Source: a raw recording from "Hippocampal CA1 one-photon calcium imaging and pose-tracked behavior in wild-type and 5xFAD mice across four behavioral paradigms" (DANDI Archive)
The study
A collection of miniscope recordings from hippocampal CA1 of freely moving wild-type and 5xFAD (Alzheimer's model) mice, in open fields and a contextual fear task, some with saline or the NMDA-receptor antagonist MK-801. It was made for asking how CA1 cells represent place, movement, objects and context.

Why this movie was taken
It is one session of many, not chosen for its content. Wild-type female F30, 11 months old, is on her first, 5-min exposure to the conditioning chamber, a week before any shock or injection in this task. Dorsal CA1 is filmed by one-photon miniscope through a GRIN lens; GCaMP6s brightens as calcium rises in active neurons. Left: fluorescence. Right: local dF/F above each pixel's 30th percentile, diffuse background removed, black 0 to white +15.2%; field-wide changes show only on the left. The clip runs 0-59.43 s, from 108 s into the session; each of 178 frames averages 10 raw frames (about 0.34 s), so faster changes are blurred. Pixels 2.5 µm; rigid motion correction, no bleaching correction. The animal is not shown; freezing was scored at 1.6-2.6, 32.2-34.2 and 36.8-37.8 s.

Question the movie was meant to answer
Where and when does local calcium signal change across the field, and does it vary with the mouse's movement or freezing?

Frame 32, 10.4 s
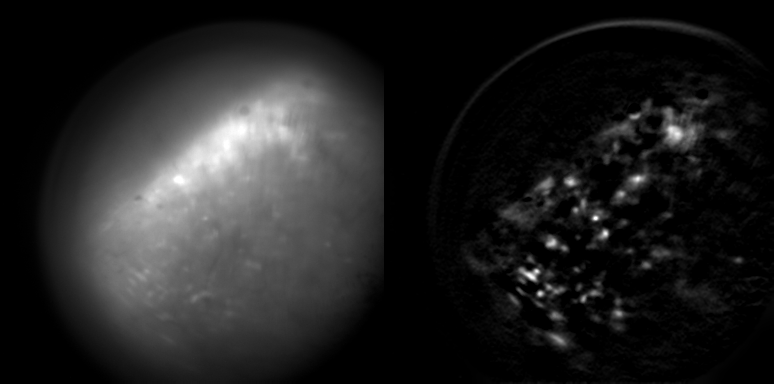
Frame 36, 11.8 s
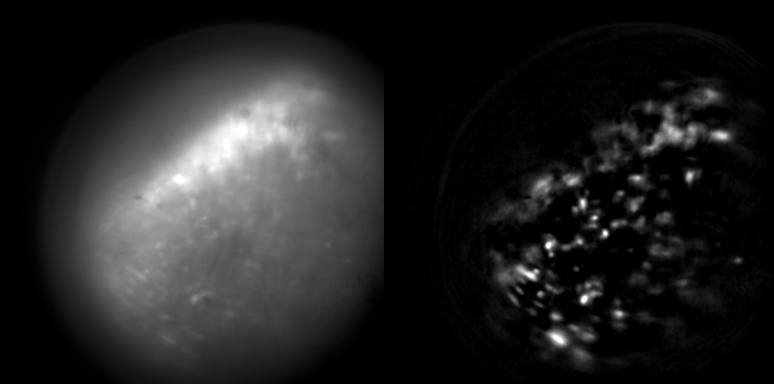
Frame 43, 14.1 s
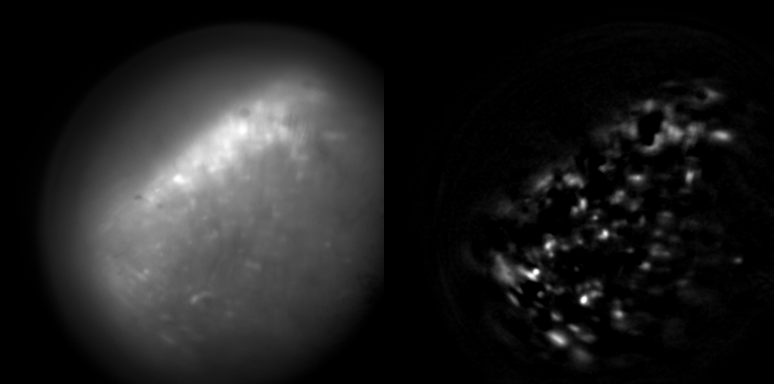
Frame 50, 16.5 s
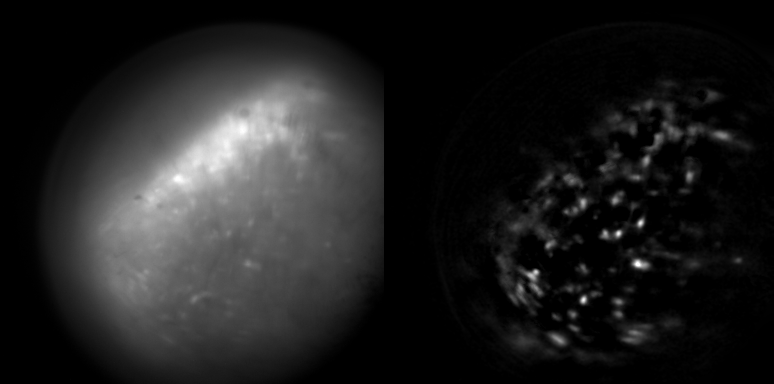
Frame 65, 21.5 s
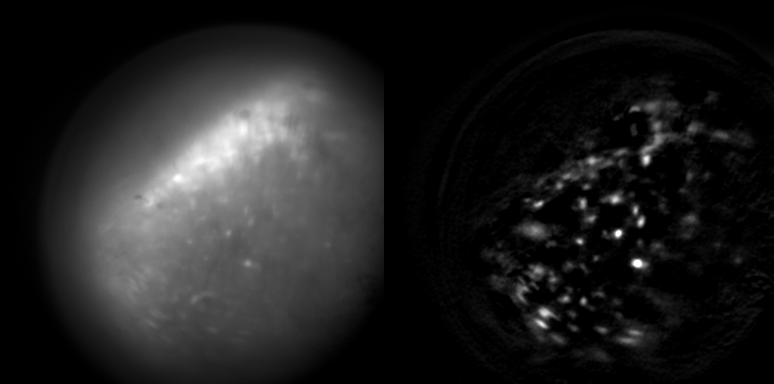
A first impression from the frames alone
The two field-wide recruitments appear to share early members: the same central cell and the same band-end patch. In the aligned close-ups, the central source at 10.1-11.8 s and the small source that appears by 45.7 s lie at essentially the same position, and the far-end band patch lights up at the same place in both episodes. My notes described the central sources as different cells. Both sources come on within about 1-2 s of the start of each field-wide rise, roughly 35 s apart, and are weak or absent for most of the gap. Other strong members, such as the cell beyond the centre at 10.4 s and the lens-margin pair at 45-47 s, are not shared. This would fit a small repeated core inside largely different ensembles: a return to the same place, or cells tuned to the state or input behind the field-wide rise. Known: place cells refire on revisits. Inference: that these are the same cells and that the overlap exceeds chance. Both episodes also share a similar displacement of the tissue relative to the lens, so refocusing onto the same plane is a serious alternative.

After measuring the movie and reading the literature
One cell fires twice; group overlap is chance-level
In a mouse exploring a new chamber, the same small hippocampal cell and the same bright patch light up in two bursts of activity about 35 seconds apart, but the two bursts share no more cells than chance predicts.

Not testable here: why the cell refired. The clip carries no position, and sources were not demixed. The test that could be run on the proposed core, shared membership against chance, came out against it.

CA1 cells often fire more than once while a mouse explores, so one cell appearing in two population waves matters only if the waves share more members than their sizes predict, and only if tissue has not simply come back into focus.

The sighting itself holds for 2 of 2 named sources. The compact central source lights at 9.4-10.1 s and 45.3-46.0 s, with centroids within about 0.6 px and change images correlated 0.96. It reaches 14-15% local dF/F against 0.24% noise, is visible in the left fluorescence panel, and decays slowly. It fires again at 51.0 s. A bump near 21 s belongs to a neighbour. The patch returns at the same place (r=0.88). 'Early in both' fails for the cell: 22 of 42 onsets precede it in the second rise.

Both rises coincide with tissue shift up to 2 px. For the cell, only 1 of 11 upward shifts over 1 px accompanies a rise above 3%, and its second rise came while the shift was shrinking. That one shift is at its first onset, and weak motion coupling of 1-3% remains, so the first onset alone would not exclude refocusing. The patch is more strongly coupled (r 0.65-0.79; about 1-1.5% of its 5-11% rise).

Of 211 thinned sources, 43 and 39 join the rises and 7 join both; 7.2 are expected (p=0.60-0.62). Early members share 3 where 1.34-1.38 are expected (p=0.13-0.15), but two of these three are displacement-coupled; without such sources it is 1 against 1.08. A circular-shift null gave p of 0.003 or less, but it removes the bursts and so tests synchrony, not membership. Five planted shared cells are detected, three are not, so a core of up to about four stays possible.

In the 5 other movies, 1 (F54) shares more than chance between its two largest bursts (p=0.008; 0.038 with coupled sources removed; uncorrected). Over all 60 burst pairs in six movies, 4 reach p<0.05, 3 expected.

The record does not report this, and no source paper was found. PMC6971911 already measures repeated CA1 synchrony with shared cells in a novel context. I read this as ordinary refiring of one cell, with a patch partly brightened by motion.

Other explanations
1. Refocusing, central cell: 4%. Against refocusing: of 11 frames with an upward shift over 1 px in two frames, only 1 (9.4 s) has a central rise over 3%; the 45.7-46.0 s rise (+10%) occurs as displacement FALLS by 0.9-1.2 px; the 51 s rise has +0.4-0.5 px; at the maximum, 2.6 px, the trace is near baseline. For refocusing: the rise-1 onset at 9.4 s does coincide with a +1.6 px shift, the two shifts at 44.0-44.3 s carry +0.9 to +1.3%, a -1.5 px shift at 50.0 s carries -2.8%, and weak correlation remains (0.24 with displacement at 12.5-43.5 s, 0.25 for changes at 46-57 s; slopes 0.23-0.71% per px). So motion may modulate it by 1-3%, not make a 14% transient.
2. Refocusing, patch: partial contribution, 90%; whole explanation, 15%. Changes follow displacement (r 0.65 outside the rises, 0.79 at 46-57 s) at 0.6-0.8% per px, about 1-1.5% of 5-11%; it stays lit after displacement returns to zero at 11.8 s. A non-linear focus effect is not tested.
3. Displacement makes the two maps look alike: supported. One-second change vectors reach r=0.34 between rise starts; any two same-direction shifts give median 0.26, opposite shifts -0.30.
4. Repeated core of 2-4 cells: 5%, not excluded.
5. Neighbour confusion: rejected for rises 1, 2 and 51 s; true at 21 s.
6. Independent circular shifts give p<0.001 to 0.003 for the same overlap, against my reading; that null destroys the bursts, so it tests synchrony, not membership.

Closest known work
Nearest: PMC6971911 (passages opened): freely moving mice, CA1 microendoscope, novel context; repetitive synchronous population activity and cells shared between ensembles measured. Same setting and question; it uses demixed cells and whole sessions, where here two rises in one clip show chance overlap. What is left as new: nothing beyond this one example.
PMC12517686 (passages opened): CA1 synchronous ensembles in novel exploration, voltage imaging, about 25 ms; much faster timescale.
PMC9793868 (passages opened): CPFE task, CA1 calcium imaging, ensembles matched across days; across-session reuse.
PMC8775446 (passages opened): CA1 place-cell tuning over repeated visits in a novel maze; makes refiring on revisits ordinary; no burst overlap test in passages read.

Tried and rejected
Phase correlation was too insensitive for displacement; a gradient fit to the lens rim replaced it. Hypergeometric null ignores event counts; circular shift destroys bursts; both replaced by the count- and time-preserving permutation. A 21 s event of the central cell was a neighbour. Not possible: demixing, full 5-min session, mouse position, registration to the other F30 movie. Processing checks: the rise is in the left raw-fluorescence panel too, so it is not made by the right panel's background subtraction, 30th-percentile baseline or clipping. Averaging 10 frames (0.34 s) blurs onset order but cannot create a transient lasting seconds. The 60-s excerpt does limit it to two large rises and biases which events are seen. One-photon out-of-focus light may merge cells in the patch.

